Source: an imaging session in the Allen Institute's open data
# Somatostatin cells in the visual cortex of a stop-and-go mouse

About every five seconds for an hour, this mouse braked from a run, usually licked a water spout, and set off again. Its habit exposed something in its visual cortex. When it stopped to lick, the somatostatin (Sst) inhibitory cells of two visual areas lost about a third of their response to the picture on the screen. A second later they responded more strongly than before, mainly when the eye had just moved. Stopping scaled down each picture's pattern of active cells, whereas looking aside rearranged it.

The session held two further surprises. A film that earned the mouse nothing brightened the same cells about three times as much as the task did. And five cells, all in the higher visual area, worked in reverse, active on a blank screen and suppressed by pictures.

## The circuit and the experiment

From other work, Sst cells are known to inhibit the dendrites of pyramidal cells, the main excitatory cells of cortex. Pyramidal cells excite them through synapses that strengthen during a train of spikes, so Sst cells turn sustained local activity into inhibition of the neighbourhood (Obermayer et al., 2018, Nature Communications). They also trade inhibition with VIP cells, another class of interneuron. VIP cells favour faint stimuli and Sst cells strong ones (Millman et al., 2020, eLife).

Here, calcium signals of 82 Sst cells were imaged about 11 times a second in one adult male mouse. Thirty-five lay in primary visual cortex (V1), at depths of 148, 220 and 322 µm. Forty-seven lay in the neighbouring lateral visual area (LM), at 158, 229 and 292 µm. Activity is given as brightening, the percentage rise of a cell's fluorescence above rest.

One of eight natural images flashed for a quarter of a second every 0.75 s, and the mouse earned water by licking within 0.75 s of a change of image. About 4% of flashes were left out. The mouse had met these images in three earlier sessions. Five minutes of grey screen came before and after the task, and a 30-second film, shown ten times, closed the session.

The mouse's score looks like guessing. It was rewarded on 45% of 149 changes and licked on 41% of 22 sham changes. Yet it licked within 1.25 s of 86% of real changes, against 64% of the few shams and 43% of unchanged flashes at a similar time since its last lick. On missed changes the median lick came at 0.93 s. This mouse mixed regular guessing with real detection, and its answers often came too late.

Flashes excited 77 of the 82 cells, called the image-driven cells below. Their population signal began to rise roughly 50 to 80 ms after a flash began and peaked near its end.

## 1. Stopping to lick turns the Sst response down by a third

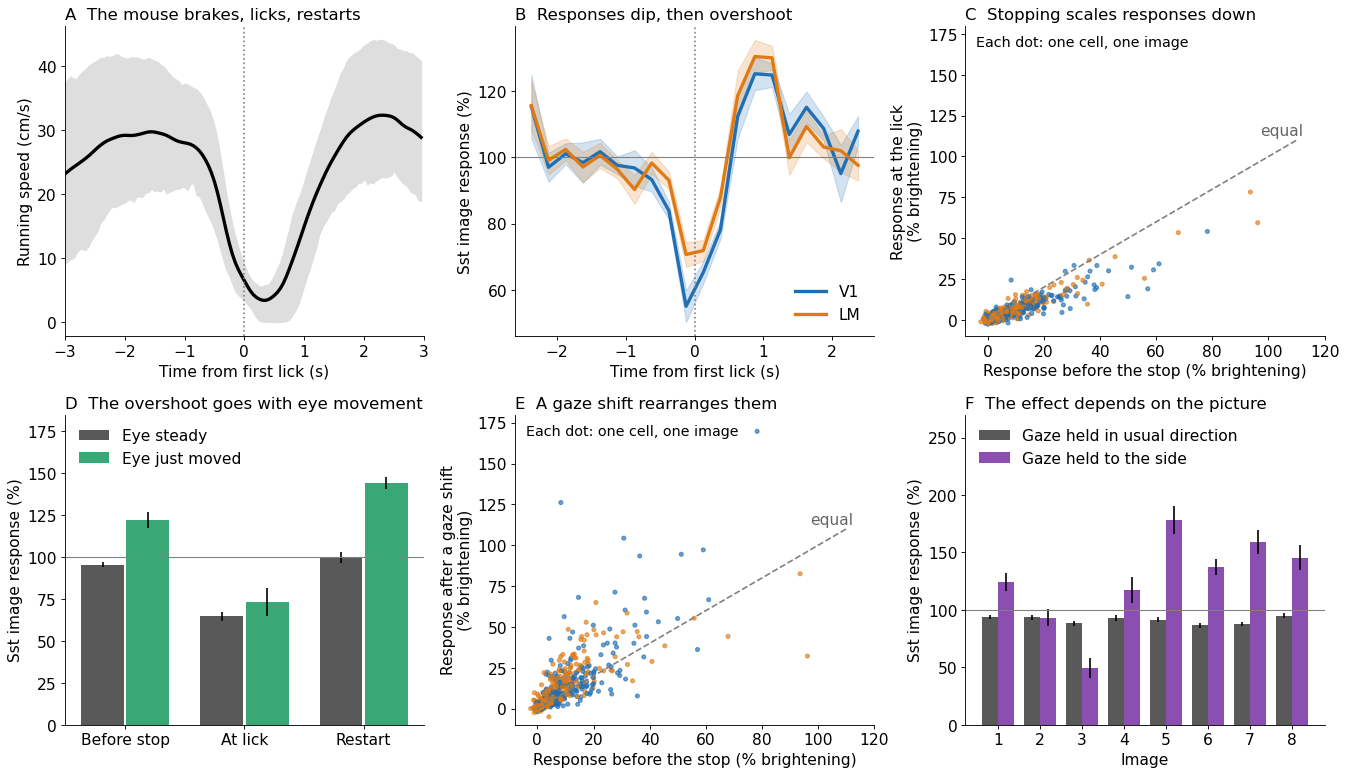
The mouse made over 500 bouts of licking well away from any image change or reward. It began braking about 0.6 s before the first lick and was moving again about 0.9 s after it (panel A). For flashes that coincided with the first lick, the Sst response fell to 65% of its size one to two and a half seconds earlier (95% interval, 60 to 69%). V1 fell to 61% and LM to 71% (panel B). The response dropped in 72 of the 77 cells, at every depth and for all eight images, and the dip was as deep late in the hour as early.

Large and small responses shrank roughly in proportion, and the pattern across cells and images survived, with a correlation of 0.93 (panel C).

The dip accompanied the act more than it foretold it. About 0.4 s before the lick, with braking already under way, the response was still at 89%. Stopping seemed to matter more than licking. With the eye steady, responses stood at 66% when the mouse was still without licking and 63% when it was still and licked. After a reward they stayed at 65% for about two seconds of drinking.

Pupil size barely changed at the lick, the eye stayed open, and the dip was undiminished when the gaze held steady. The brain did shift by a few micrometres at each stop, and the dip was shallower for the smallest shifts than for the largest (78% against 59%), so movement of the tissue may contribute. But similar shifts during licks on the grey screen changed the cells' resting brightness by only 1%. The surrounding mesh of Sst fibres, which should be less sensitive to focus, dipped nearly as much as the cell bodies.

Running is known to increase Sst responses to visual stimuli while doing little to these cells in darkness (Pakan et al., 2016, eLife; Dipoppa et al., 2018, Neuron). This session shows that the gain can fall and recover within about a second. The likeliest cause is a brief drop in excitation from pyramidal cells. A lapse in acetylcholine, whose cortical axons signal running (Yogesh and Keller, 2024, eLife), or a burst of VIP inhibition could also produce it. None of these was recorded.

## 2. The overshoot at the restart follows a sideways glance

Between 0.6 and 1.3 s after the lick, Sst responses rose to 126% of their earlier size (interval, 120 to 131%). It is tempting to read this as a signal for setting off, but the mouse often shifted its gaze as it restarted, nine times in ten to the same side. A clear shift preceded 51% of restart flashes, against 10% of flashes before the stop. After such a shift the response was 145%. With a steady eye it was 99%, and the overshoot was gone (panel D).

Unlike the dip, this was no simple scaling. The pattern across cells and images correlated only 0.75 with the pattern before the stop, and about three in ten strong responses shrank (panel E). Nearly the same altered pattern appeared when the eye was merely held to that side (correlation 0.95). The response to one picture then fell to 50%, while that to another rose to 178% (panel F). On the grey screen, gaze shifts moved the typical image-driven cell by less than one percentage point.

The cause is therefore probably visual for the most part: a glance brings different parts of the picture onto the patch of retina that feeds each cell. With the eye held aside, the summed response faded from 152% on the first flash to 103% from the third onward, as if fresh inputs were adapting. Adaptation may not be the whole story, since cells that gained most from a new image tended to gain least from a gaze shift (rank correlation −0.30). Even a shift back to the usual direction raised responses by about a sixth, so a movement signal may contribute.

## 3. A few dozen inhibitory cells identify the picture

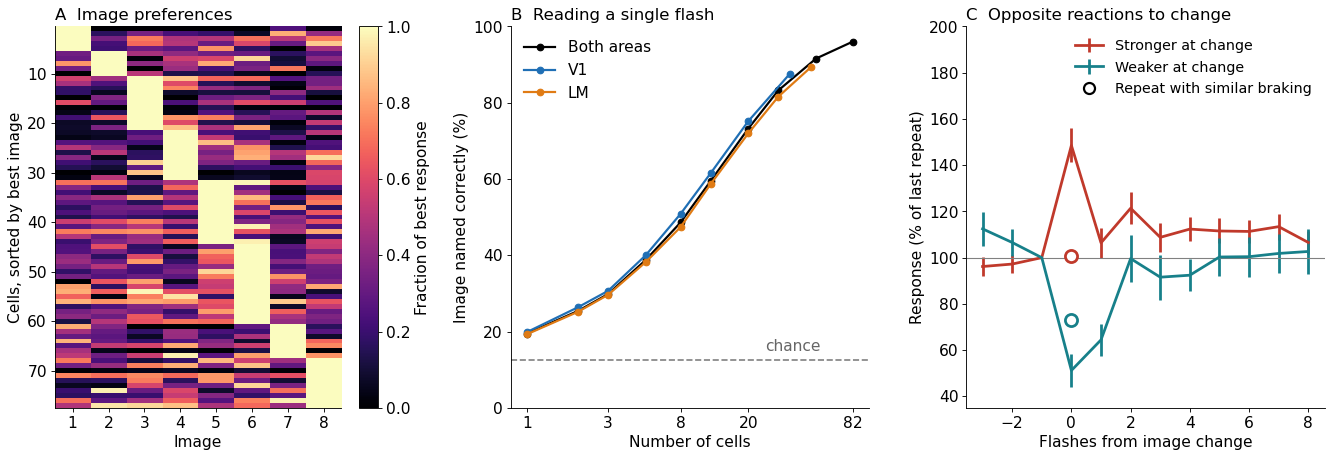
Sst cells are often pictured as reporting the summed activity around them, but these cells had preferences of their own. Eighty of the 82 distinguished among the images more than shuffled image labels allowed. The typical image-driven cell gave at least half its best response to three of the eight images, and 15 cells did so to only one. Every image was the favourite of at least five cells (panel A).

A linear readout, tested on stretches of the session it had not learned from, named the image in a single flash 97% of the time, where chance is 12.5%. One randomly chosen cell gave 20%, eight gave 51%, twenty gave 74% and fifty gave 93% (panel B). The fibres around the cells also gave 93%, but removing their light left the cells' score intact. V1 and LM were about equally informative per cell. The 82 cells also told running from standing 83% of the time, against a chance level of 50%.

The image code weakened during the lick, from 98% to 88% correct, but it did not fail when the mouse did. The cells identified the new image on 66 of 67 rewarded changes and on 81 of 82 missed ones. The mouse's misses therefore did not come from the picture failing to reach these areas.

Each Sst cell probably samples a biased set of pyramidal cells or, as the effect of gaze suggests, a limited patch of the visual field.

## 4. A new image strengthens some cells and weakens others

The summed Sst response to a changed image was 95% of the response to the preceding repeat (interval, 87 to 102%). But the mouse usually braked at a change, which itself lowers the response. Against repeats of the same image with similar braking and gaze, a change raised the sum by 15% (interval, 9 to 21%).

The sum hid two opposite reactions. Fifteen cells responded significantly more to a change than to the preceding repeat and fifteen significantly less, with both kinds in both areas. A cell's leaning was stable between the two halves of the session (correlation 0.68). On changes not used to select them, the enhanced cells responded 49% more and the weakened cells almost 50% less. Both groups were close to their usual level within about three flashes (panel C).

Braking explained none of the enhancement but about half of the weakening, which shrank to 30% against repeats with similar braking (open circles). The pattern across cells told a change from a repeat about 80% of the time, whether or not braking was matched.

The enhanced cells were also the quick ones. They reached half their ordinary flash response at a median of 93 ms, against 143 ms for the weakened cells, although this link was clear only within LM. Sst cells are known to include both depressing and sensitizing types during sustained stimulation (Heintz et al., 2022, Nature Communications). A plausible guess is that the quick cells inherit input that tires with repetition, while the slow cells depend on recurrent activity that is more sensitive to the animal's state.

## 5. The film reveals how little of their range the task used

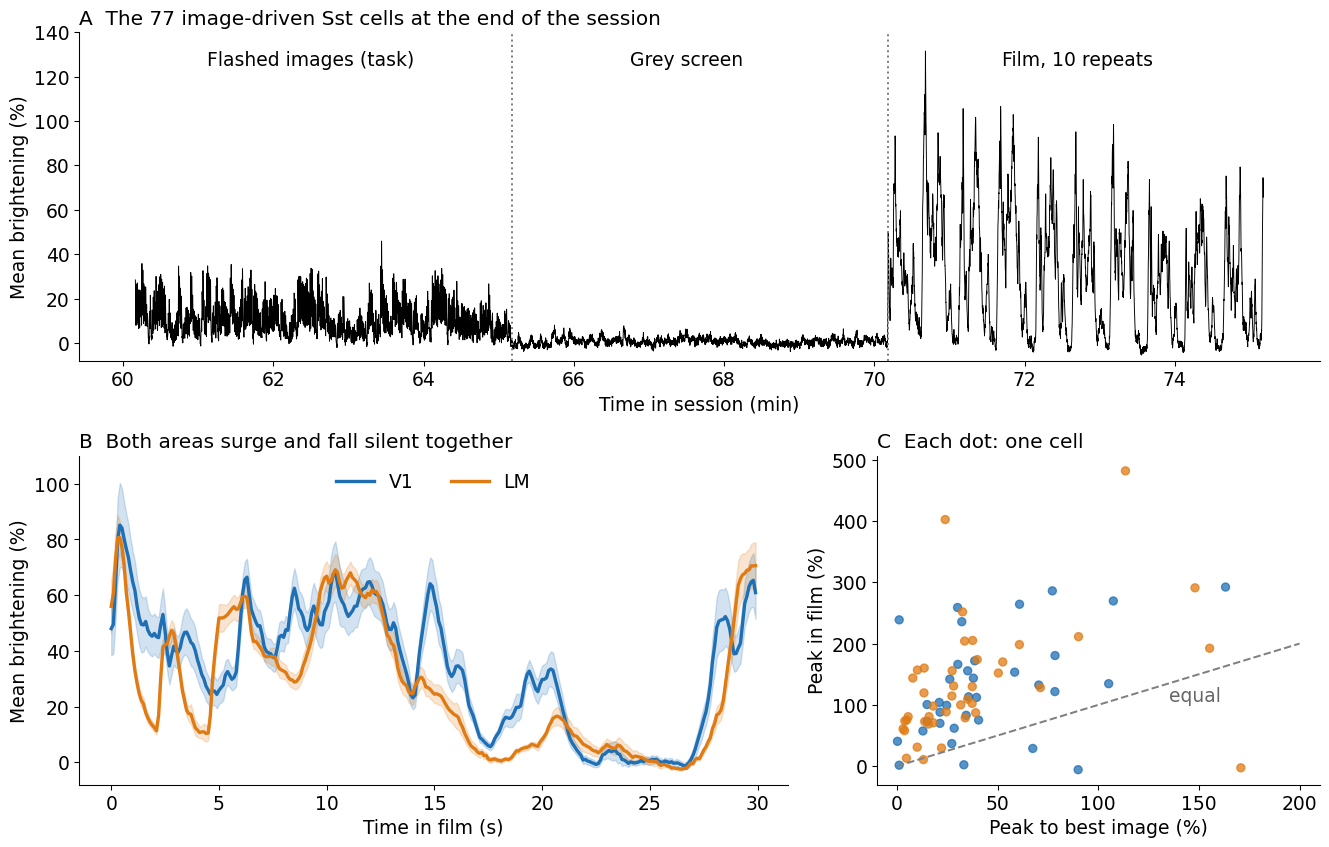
On the grey screen most image-driven cells were nearly silent, even while the mouse ran. Above that level, they averaged about 10% brightening during the task and 30% during the film (panel A). The median cell peaked at 32% for its best image and at 113% for its best moment of film. The median ratio within a cell was 3.8, and 61 of the 77 cells at least doubled their peak (panel C). The ratio in spikes may differ, since brightness is not proportional to firing.

The film did not simply switch the cells on. Each followed a repeatable course, with a median correlation of 0.93 between the averages of alternate showings. V1 and LM rose and fell together (correlation 0.82). They averaged 48% over the first fifteen seconds and then, between seconds 24 and 27, sat at their grey-screen level although the film was still playing (panel B). Running speed was the same in both stretches. The mean response declined from 39% in the first three showings to 23% in the last three.

Running does not explain the film's advantage, which held both when the mouse ran (30% against 10%) and when it stood (28% against 7%). The pupil was wider during the film, so arousal may have amplified the response. It was almost as wide during the quiet grey period just before.

Duration explains part of the difference. Images filled only a third of the task's time, and calcium accumulates under continuous drive. Even so, over an interval as short as one flash, the steepest rise in the film was 2.2 times that for the best image. The film also offered many more scenes than eight. A plausible mechanism is that continuous, moving input keeps pyramidal cells firing long enough for their synapses onto Sst cells to strengthen, whereas a brief flash cuts this short.

There were striking exceptions. Two superficial cells, one in each area, answered one or two task images with peaks of about 90% and 180% and ignored the film entirely.

## 6. Five LM cells are active between the pictures

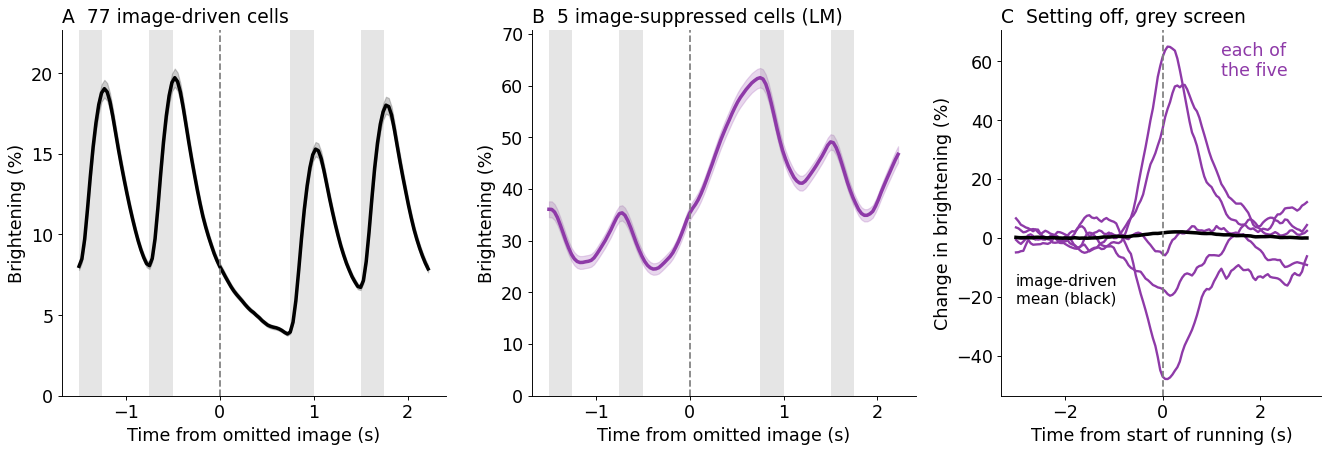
When a flash was left out (dashed line; grey bars mark the images), the image-driven population simply kept fading (panel A). Five cells did the opposite. Flashes on average suppressed them, and they recovered during each grey gap. Across 175 omissions, four of the five climbed further, and the fifth held its level. As a group they rose from about 35% to about 60% (panel B). Only one image-driven cell, also in LM, rose significantly during omissions.

All five lay in LM, four at 292 µm and one at 229 µm. With so few cells, their absence from V1 could be chance. Their reversed sign was present in their raw fluorescence, so it was not created by removing background light.

They were also among the nine cells with the clearest spontaneous activity on the grey screen. The film lowered their mean activity to between 21% and 79% of the grey-screen level. Two of them gave their strongest film response in the very stretch where the majority fell silent.

They carried movement signals that needed no picture. Across 93 starts of running on the grey screen, two brightened by 44 and 59 percentage points, two others dimmed, and the typical image-driven cell changed by less than one point (panel C). The rise began before the wheel got going, but most starts followed a pause of under a second and came with a gaze shift, so it need not anticipate running.

Suppression by images and ramping through omissions are known from VIP cells viewing familiar images in this task (Garrett et al., 2020, eLife). Finding them in Sst-labelled cells is unexpected. The simplest explanation is a steady drive, held down by image-evoked inhibition and released in the gaps, which requires no prediction of the missing image. Three of the cells overshot their grey-screen level during omissions, however, so rebound or expectation may add to it. They could be a distinct Sst subtype, or other interneurons caught by the genetic label.

## 7. Neighbours share little, and LM cells rise faster than V1 cells

Within an area, the similarity of two cells' image preferences was unrelated to their sideways separation (rank correlation −0.02). Their flash-to-flash fluctuations were weakly shared and fell off gently: a correlation of 0.12 within about 100 µm, 0.09 beyond 200 µm, and 0.07 between V1 and LM. These values at least halved during running with a steady gaze, though the gradient remained.

Preferences were more alike at the deepest level sampled in each area. In V1 at 322 µm their average similarity was 0.48, against about zero at the two shallower depths. In LM it was 0.22 at the deepest level and under 0.1 above. Deeper Sst cells may draw on a more uniform pool of input, but the samples are small. The deep V1 field also drifted in focus, and two of its nine cells are probably second views of the same neurons; without them the similarity was 0.40.

The areas also differed in speed, and in an unexpected direction. Among clearly responding cells, the 29 in LM reached half their peak at a median of 105 ms, and the 31 in V1 at 141 ms. Every LM depth was faster than every V1 depth. This need not mean that visual information reaches LM first. V1's Sst cells kept building through the flash while LM's levelled off early, as expected if the V1 cells rely more on slowly strengthening synapses. The two fields may also have viewed different parts of the images.

## What this suggests about the circuit

In this mouse, the picture and the direction of gaze largely decided which Sst cells responded, while stopping scaled the response down to about two thirds within a second. The task kept most of the cells far below what they could do, and a small group in LM was active when the rest were quiet.

If these calcium signals reflect inhibitory output, pyramidal dendrites receive picture-specific inhibition that relaxes just as the mouse stops to check for water. Whether that opens a useful window for feedback or learning, or merely follows a drop in excitation, cannot be decided from Sst cells in one animal on one day.

